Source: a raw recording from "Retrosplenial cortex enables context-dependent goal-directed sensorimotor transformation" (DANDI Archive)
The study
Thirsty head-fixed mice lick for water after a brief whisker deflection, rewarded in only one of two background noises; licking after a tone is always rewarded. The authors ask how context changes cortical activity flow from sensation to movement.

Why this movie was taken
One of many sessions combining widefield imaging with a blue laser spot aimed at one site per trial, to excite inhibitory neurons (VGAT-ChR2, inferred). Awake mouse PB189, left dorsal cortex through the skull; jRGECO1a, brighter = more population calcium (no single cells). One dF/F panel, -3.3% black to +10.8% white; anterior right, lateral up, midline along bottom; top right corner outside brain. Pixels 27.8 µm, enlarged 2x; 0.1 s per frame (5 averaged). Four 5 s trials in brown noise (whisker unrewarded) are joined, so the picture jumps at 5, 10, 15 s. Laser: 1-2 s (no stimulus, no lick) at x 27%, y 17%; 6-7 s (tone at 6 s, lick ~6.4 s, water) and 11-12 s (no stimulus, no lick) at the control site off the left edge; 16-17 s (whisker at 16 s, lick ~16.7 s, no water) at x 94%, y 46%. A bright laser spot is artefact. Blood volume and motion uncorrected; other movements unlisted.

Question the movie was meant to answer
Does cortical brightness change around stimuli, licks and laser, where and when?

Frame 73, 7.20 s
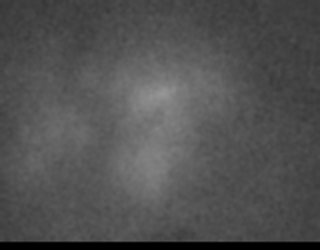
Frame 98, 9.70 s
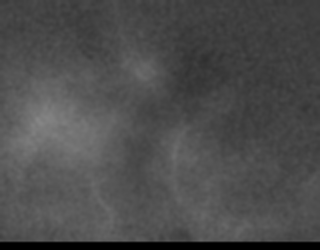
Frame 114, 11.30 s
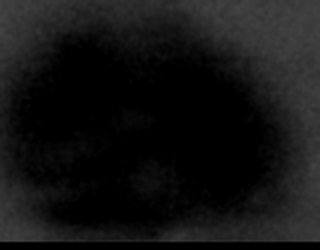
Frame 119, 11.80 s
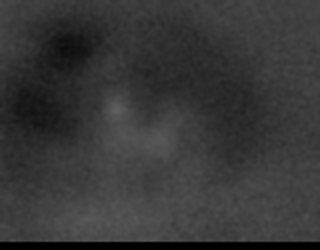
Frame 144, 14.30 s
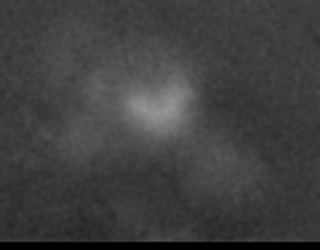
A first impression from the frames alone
Awake cortex drops almost as a whole about 0.3 s after control light comes on, then restarts from central islands. Seen: cortex is near baseline at 10.8 s. By 11.3 s most areas are at or below the display floor while the margins stay grey. Faint central and medial patches stay just above the floor, and whisker and more medial foci lead recovery at 11.8 s with the light still on. Known: synchronous down states occur in quiet wakefulness, and VGAT-ChR2 interneurons are light sensitive. Inference: this is either a spontaneous global down state that happened to fall in the light window, or the 'control' light triggers a brief cortex-wide withdrawal of excitation through stray light, a seen flash or a thalamic pause. Recovery during the light argues against steady inhibition but not against a transient one. If light-triggered, the study's baseline condition is not neutral. The notes say visual cortex also fell in four other control trials, but they do not report this whole-cortex extent there.

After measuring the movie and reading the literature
Visual cortex quieter during "outside-brain" control light
Light aimed just outside the brain as a control came with a drop in visual-cortex signal in 5 of 5 no-stimulus trials (two mice), and in 1 of those 5 nearly the whole imaged cortex dipped together for about a tenth of a second; whether the light caused either is untested.

The deciding comparisons, many matched no-light trials and ChR2-negative jRGECO1a mice, could not be made here, so what follows is an association.

In this trial the mouse had no stimulus and did not lick; blue light was parked just behind the imaged cortex as a control. The first reader saw the cortex go dark almost as a whole 0.3 s later. That is real: at 11.3 s, 97% of active pixels lie more than 1.5% below the display zero, and 96% fell by more than 1% in one 0.1 s frame, while the corner outside the brain did not change. No other moment in six movies is as extensive. But it is one event, and not a clean switch-off: frontal cortex was sinking before the light, V1 by 11.1 s, and a central island was back by 11.4 s. The display floor hides the depth, and population calcium cannot show silence.

The more repeatable finding lies underneath. In 5 of 5 no-stimulus control-light trials, from two mice, V1 lost 2.0-3.7%, within 0.1 s in four. Over 16 laser trials in three mice, V1 relative to the rest of cortex was lower the closer the beam (rho 0.72), and distant beams raised V1 in 3 of 3 no-stimulus trials. Comparing the five with the other four no-stimulus laser trials by exact permutation gives p=0.03.

Several measurements count against a light effect. In one control-light tone trial V1 rose with the lick response. In one of the five V1 first rose. In two of the five it was already falling before light. Falls of this size occur in 11% of windows without light, and V1 fell by 2.4 and 1.1% in two missed whisker trials without laser.

I still favour a light-linked posterior fall (75%), most simply through the beam's tail reaching ChR2 interneurons, which is inferred. Published VGAT-ChR2 measurements allow such reach: interneurons driven beyond 1 mm, suppression about 1 mm further. A seen flash should excite visual cortex.

For the global trough I favour a spontaneous swing meeting that fall (55%) over light-triggered withdrawal (25%): 4 of 5 control trials do not go global, and two thirds of cortex can fall at once without light. Yet the two most extensive troughs both lie in control light, and interneuron activation can end up states in awake mice.

The paper uses this light as its reference; the passages found report no cortical effect of it, and its figures were not viewable. The claim covers only these trials in two mice.

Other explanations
Light-triggered global down state (posterior suppression tips an idling cortex into a brief off period): about 25%. For: timing on the +0.3 s dip; interneuron activation can end up states in awake mice (PMC5444901). Against: 1 of 5 trials; frontal fall began before light; population calcium cannot show silence.
Purely spontaneous, light irrelevant to the trough: about 20%. For: ongoing swings with falls over two thirds of cortex without light. Against: posterior fall in 5 of 5 control trials.
For the posterior fall, chance or trial timing (laser always comes 1 s into the trial, after a quiet wait): about 25%. For: missed whisker trials without laser also lose V1 signal. Against: far beams at the same time raise V1 in 3 of 3 no-stimulus trials.
Seen flash suppressing visual cortex: about 15%. Against: far beams raise V1.
Artefact: under 5% for illumination, blood (too fast for a one-frame fall; knowledge) or indicator photochemistry, which brightens jRGECO1a locally. Motion was not measurable: frame-to-frame shift estimates are noisy, up to 1.4 display pixels, 0.7 at 11.3 s; a broad smooth fall with quiet margins does not look like motion.

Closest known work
Nearest opened: PMC6892606 (passages): in VGAT-ChR2 mice the light tail drives interneurons more than 1 mm away at high power, pyramidal suppression extends about 1 mm further, with offset rebound. Same: distance-limited spread. Left as new: suppression during a nominally off-brain control beam, and one whole-cortex trough in it.
PMC11543908 (passages): lasers in opsin-free mice in darkness activate visual cortex (473 nm latency about 142 ms). Same: off-target visual effect, as with far beams here. Differs: opposite sign to the control beam.
PMC5444901 (passages): PV/SST activation during an up state causes down transitions, including awake. Differs: local recordings, targeted stimulation.
Abstract openings only: PMC4686123 (retinal activation by laser light), PMC8457825 (side effects of inactivation outside the target), PMC7835516 (fast spread of bursts under isoflurane).

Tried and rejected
Illumination drop or dropped frame: outside-brain corner flat. Display clipping: hides depth, but the extent measure at -1.5% lies above the floor. Averaging: 5 raw frames per frame cannot create a cortex-wide fall, and it blurs onset to 0.1 s; the 25th-percentile subtraction moves zero per pixel but not the frame-to-frame fall. Joining of trials: 11.3 s is inside a trial, 1.3 s after a join. Excerpting: the four trials per movie are a selection I cannot judge, so rates cannot be generalised. Unusually fast local fall: not faster than elsewhere (-3.8%, clipped, against -3.5 to -4.0%), only wider. Frontal fall as a consistent control-light effect: rejected (-2.4, 0.0, -0.5, +0.2, -1.0%). tdTomato: V1 +0.9 and -0.2% in two control-light whisker trials, so not matched to no-stimulus trials. Searches for a non-neutral outside-brain control and awake global down states in widefield data found no direct match.

